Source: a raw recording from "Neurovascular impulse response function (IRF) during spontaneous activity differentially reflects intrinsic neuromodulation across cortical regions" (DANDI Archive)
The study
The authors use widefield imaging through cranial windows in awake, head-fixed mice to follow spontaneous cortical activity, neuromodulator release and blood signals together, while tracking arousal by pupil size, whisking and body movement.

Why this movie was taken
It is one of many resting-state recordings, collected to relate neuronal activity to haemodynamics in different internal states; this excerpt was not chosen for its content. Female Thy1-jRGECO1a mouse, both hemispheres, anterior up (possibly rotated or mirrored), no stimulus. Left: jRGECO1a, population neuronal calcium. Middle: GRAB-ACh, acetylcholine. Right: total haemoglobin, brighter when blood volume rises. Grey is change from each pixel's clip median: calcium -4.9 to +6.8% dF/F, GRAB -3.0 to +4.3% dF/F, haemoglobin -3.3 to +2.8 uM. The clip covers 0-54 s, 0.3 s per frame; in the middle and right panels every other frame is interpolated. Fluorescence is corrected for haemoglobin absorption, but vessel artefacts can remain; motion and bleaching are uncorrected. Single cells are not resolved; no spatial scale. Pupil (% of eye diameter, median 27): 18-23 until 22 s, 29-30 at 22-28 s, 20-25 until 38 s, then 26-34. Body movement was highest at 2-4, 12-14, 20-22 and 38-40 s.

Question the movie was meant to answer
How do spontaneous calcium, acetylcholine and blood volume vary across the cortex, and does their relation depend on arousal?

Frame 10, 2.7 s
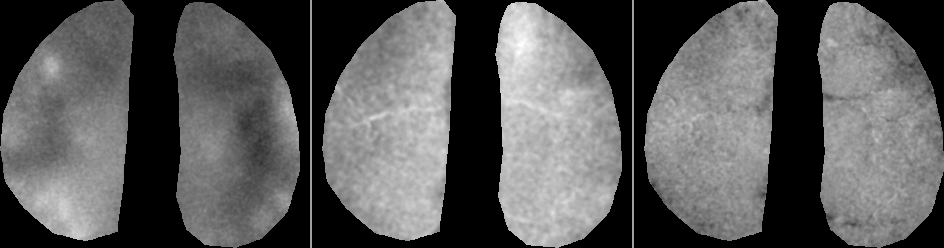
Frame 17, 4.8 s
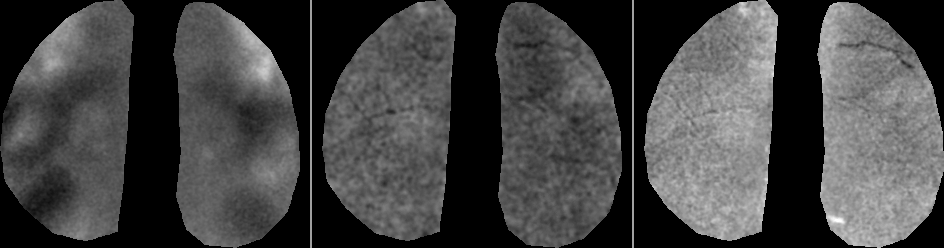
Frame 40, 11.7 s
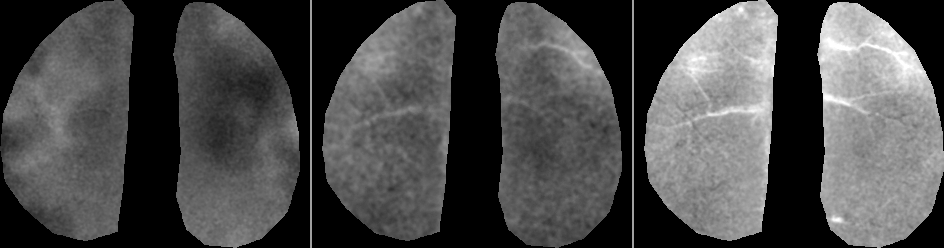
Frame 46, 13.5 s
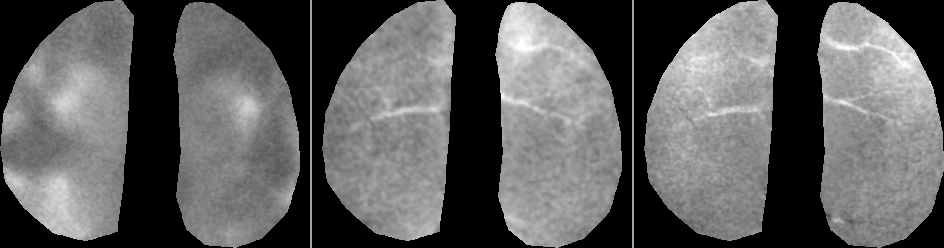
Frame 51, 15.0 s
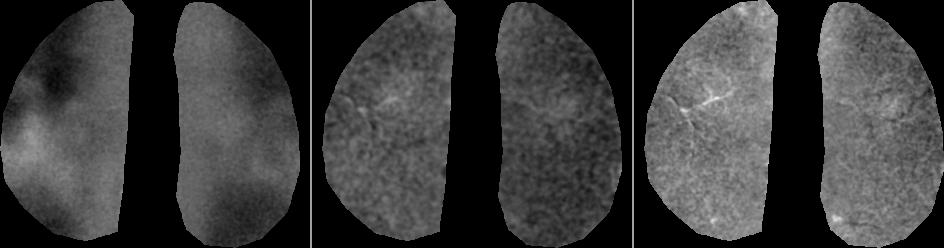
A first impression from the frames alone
A one-sided anteromedial acetylcholine focus with dynamics partly independent of the cortex-wide signal. Seen: the same region is brightest near 2.7, 13.5-13.8, 20.7, 38.1-38.4 and 49.2 s. At 49.2 s it is raised while the opposite hemisphere is at or below its median. At 27.3-27.6 s it is below its median while central cortex is near or above it. At 38.1-38.4 s it is saturated although local calcium is only moderate and blood volume is flat or falling. Inference: a pure gain difference (more sensor or better optics) would scale the global signal and should not reverse its sign relative to the rest of cortex, so a separate, lateralised cholinergic subpopulation or different local clearance is possible. Known: basal forebrain neurons project topographically and mainly ipsilaterally, so regional release is plausible. A one-sided focus repeated across pulses is not explained by the background.

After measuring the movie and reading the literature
Front-midline acetylcholine spot: partly two-sided, stronger on right
A patch of front-midline mouse cortex shows acetylcholine-sensor changes partly independent of the rest of the cortex; a weaker matching signal occurs on the other side, clearly in three other recordings but only partly in this one, so what is truly one-sided stays unsettled.

Tests that would decide the mechanism could not be run: mutant sensor, raw brightness per side, motion registration and side-resolved whisking. One test went against my first reading and is reported below.

The reader saw a real feature. In the acetylcholine panel an anteromedial patch on the picture-right has the largest fluctuations in cortex, for example 3.97% against 1.65% in its mirror and 1.40% in posterior cortex at 13.8 s. Clipping does not create it.

A multiplier alone does not describe the patch: posterior cortex explains 86% of its variance and blood volume takes this to 91%. But departing this much from the cortex-wide signal is not exceptional among cortical patches once gain is allowed for. Sign reversal is weak, since zero is each pixel's own median: 0 of 91 samples show the patch and right posterior cortex clearly opposed.

Is it one-sided? In 4 of 4 two-hemisphere movies, from three mice, the left location that best follows the right residual is also anteromedial, above the 95th percentile of left patches, with vessels and haemoglobin removed. In three movies the match is strong (0.73, 0.93 and 0.65). In the main movie it is only 0.45, or 0.31 at the exact mirror, although the signals are almost noise-free, and mirror sharing there is lower than for other cortical pairs (0.37 against 0.51). Some sharing seen earlier was carried by vessels. So a two-sided component is seen, but much of the right residual in this excerpt is not shared with the left. A second run of the same mouse shares far more.

The right residual is about 1.5 to 2.4 times the left in 3 of 3 acetylcholine movies with two hemispheres (two mice), more than the gain difference, but not in the norepinephrine-sensor mouse. Unequal sensor level, curved-window optics, sampling depth, sensor non-linearity, residual motion or real lateralised release could cause this; none was tested. A paper on an apparently similar preparation notes uneven signal and depth sampling under curved glass.

Could processing make it? Display clipping and frame interpolation were excluded by using real and unclipped samples. Median subtraction does create the apparent sign. Smoothing is far smaller than the patch. The authors' haemoglobin correction acts upstream and cannot be excluded; 54-s excerpts give few independent events.

My conclusion is a partly separate medial-frontal component, two-sided but unequal, with a one-sided remainder unsettled in this movie. Regional cholinergic heterogeneity is already described, so this is a new case of a known kind. The nearest opened paper, PMC11177117, makes no such comparison in the passages read. The source paper was not found; its abstract does not mention it.

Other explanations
1. Pure gain difference of one global signal: about 5%. For: R2 0.86. Against: reliable residual with its own location.
2. Haemodynamic or motion artefact producing the component: about 20%. For: a vessel crosses the focus; the residual map follows vessels; removing vessels lowers left-right sharing in the main movie; an anterior component exists with GRAB-NE, where the left residual correlates -0.70 to -0.80 with local Hb; in the main movie large events fall in movement bins. Against: r with local Hb 0.21; residual SD still 0.51 after 5 Hb and 5 Ca components; broad footprint. Motion not testable.
3. Truly lateralised cholinergic input or clearance: about 15%. For: the low shared fraction and reliable one-sided remainder in the main movie; right stronger in 2 of 2 two-hemisphere ACh mice; one-sided part versus whisking r 0.37 (p 0.05, the floor). Against: same mouse shares 0.73 in another run; second mouse 0.93; body movement r 0.27, p 0.15; same picture side in both mice could be rig or surgery.
4. Faster kinetics or lead: not supported. Half-rise order inconsistent over 4 pulses; lags raise R2 only 0.858 to 0.869.
About 10% is left for none of these.

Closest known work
Nearest opened: PMC11177117. Same: jRGECO1a/GRAB-ACh3.0 widefield mice with split curved windows, apparently the same kind of preparation; plots spontaneous ACh from right secondary motor cortex; says curved glass causes uneven signal and depth sampling; AAV into each neonatal transverse sinus. Differs: in the passages read, no left-right comparison or separate frontal component. Left as new: only the measurement of an unequal two-sided anteromedial residual, in 3 mice.
- Lohani et al. 2022, PMC10661869 (could not be opened; known through PMC10238096 and its title): regional heterogeneity of cholinergic signals. I could not check it for an anteromedial map or side difference, so it may already contain this.
- PMC10238096 (opened): cholinergic axons share a global state signal with a heterogeneous subpopulation; warns that same-axon segments also appear to decorrelate in walking. One hemisphere only.
- PMC13251989 (opened): GRAB-ACh photometry; prefrontal ACh to sounds largely explained by arousal and movement. No side comparison in the passages read.
- PMC8654357 and PMC7758062 (opened): rostral basal forebrain-prefrontal connectivity and birthdate topography; sidedness not tested in the passages read.

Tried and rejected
- Pure gain model: leaves a reliable residual.
- Clipping as cause: excluded.
- Haemoglobin as cause: reduces, does not remove, the residual.
- Lead/lag or derivative of the global signal: no consistent lead.
- Local calcium: r 0.06 for the right; but the left mirror residual correlates 0.50 with local calcium in the main movie.
- Sign reversal against right posterior: 0 of 91 samples.
- Departure from the global signal as unusual: within the posterior-disc range.
- My own first reading, that one-sidedness mostly fails and is explained by noise in the left: rejected for the main movie by reliabilities 0.97-1.00 and shared r 0.31-0.45.
- 'Stronger on picture-right in every animal': rejected; the NE mouse residual ratio is 0.99-1.10.
- Behaviour: 27 two-second bins, no convincing relation.
- Motion registration: not possible on median-subtracted maps.

